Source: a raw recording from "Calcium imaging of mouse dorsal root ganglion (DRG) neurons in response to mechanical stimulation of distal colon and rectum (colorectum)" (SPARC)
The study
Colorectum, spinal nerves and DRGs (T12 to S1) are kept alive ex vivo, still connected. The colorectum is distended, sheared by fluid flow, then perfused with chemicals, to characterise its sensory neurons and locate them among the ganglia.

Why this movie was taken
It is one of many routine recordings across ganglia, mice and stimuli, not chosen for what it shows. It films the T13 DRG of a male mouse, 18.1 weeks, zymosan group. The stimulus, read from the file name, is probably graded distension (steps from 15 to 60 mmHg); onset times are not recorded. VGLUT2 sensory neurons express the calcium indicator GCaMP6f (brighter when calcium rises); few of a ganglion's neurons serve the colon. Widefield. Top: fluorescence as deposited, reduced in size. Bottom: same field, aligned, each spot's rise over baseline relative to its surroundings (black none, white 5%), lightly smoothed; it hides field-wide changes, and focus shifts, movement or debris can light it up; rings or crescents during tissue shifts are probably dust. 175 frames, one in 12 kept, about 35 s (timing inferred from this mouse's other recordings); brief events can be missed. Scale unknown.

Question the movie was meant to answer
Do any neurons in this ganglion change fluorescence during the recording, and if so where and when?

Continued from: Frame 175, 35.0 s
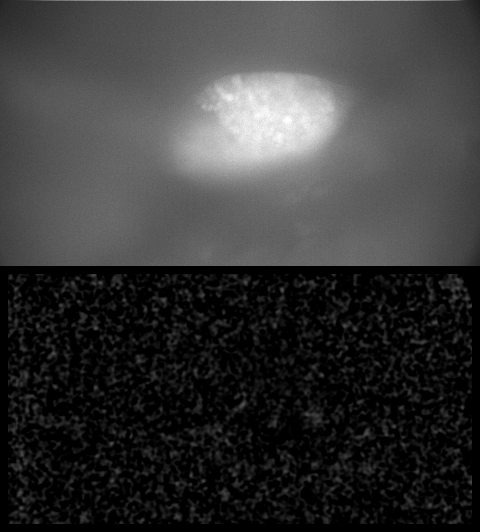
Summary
The T13 ganglion holds VGLUT2 sensory neurons whose peripheral axons can carry spikes from the gut to the soma. There, voltage-gated channels admit calcium and GCaMP6f brightens; pumps and internal stores then clear it. Most somata stayed at baseline throughout. A mid-ganglion neuron rose from 2.8 s, peaked at about 4.6 s and was back to baseline soon after 7 s, then gave a weaker transient at 18.7 to 19.9 s. A second neuron, at the end opposite the loose cluster, rose from 19.4 s, held a plateau about 15% over its resting contrast from 20.5 to 22 s, then cleared by 25.3 s. It fired again briefly at 33.2 to 34.2 s. The ganglion was displaced four times (about 5.8 to 10.2, 11.9 to 16.6, 18.3 to 23.2 and 24.9 to 29.7 s), each time further, and recoiled within a fraction of a second. These are probably the four 5-second pressure steps pulling on the nerves. The bursts did not follow them.

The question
Yes, two neurons changed. The second is the stronger case: its compact, filled soma is absent at 16.9 s, bright at 23.3 s even after the recoil removed the dust crescents, absent again at 28.8 s, and lit once more at 33.6 s. The mid-ganglion cell (2.8 to 7 s, clearest at 4.4 s; weakly at 19.1 s) rose and fell twice in one stationary soma, and both cells also brighten in the raw image. Marks beside the flank at 28.8 s are probably dust. The first cell began before any displacement. The second fired during the third hold only, began to fade about a second before its release, stayed silent through the larger fourth, and fired again with no displacement. This argues against either coding graded distension, though stimulus times are inferred and brief or deep responses could be missed.

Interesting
1. The ganglion's own movement probably reports the stimulus. Its four holds last just under 5 s, grow from about a quarter of a soma's width to about one, and release every 6.5 s. Another distension recording of this ganglion repeats this schedule; its shear-flow recordings do not. The published preparation uses 5-second steps of 15, 30, 45 and 60 mmHg [PMC6513768]. Confidence is high that distension moves it, moderate in the exact pressure times. Logging the valve signal with the camera would settle it.

2. Both active neurons fired outside the pulls, so they may be spontaneously active, perhaps serving tissue other than the colon. Two bursts falling early in the third hold could still be a response that then desensitised. Confidence is moderate in spontaneous firing. Neither cell fired detectably in the shear recording at the same focal plane. Repeating the steps many times, or tracing from the colon, would test this.

3. The second neuron held its plateau for about a second and a half, yet its small later transient halved in about 0.4 s. That points to continued firing, not slow clearance, though a saturated indicator could lengthen the plateau. Confidence is moderate. The full-rate recording, or an electrode in the soma, would show the spikes.

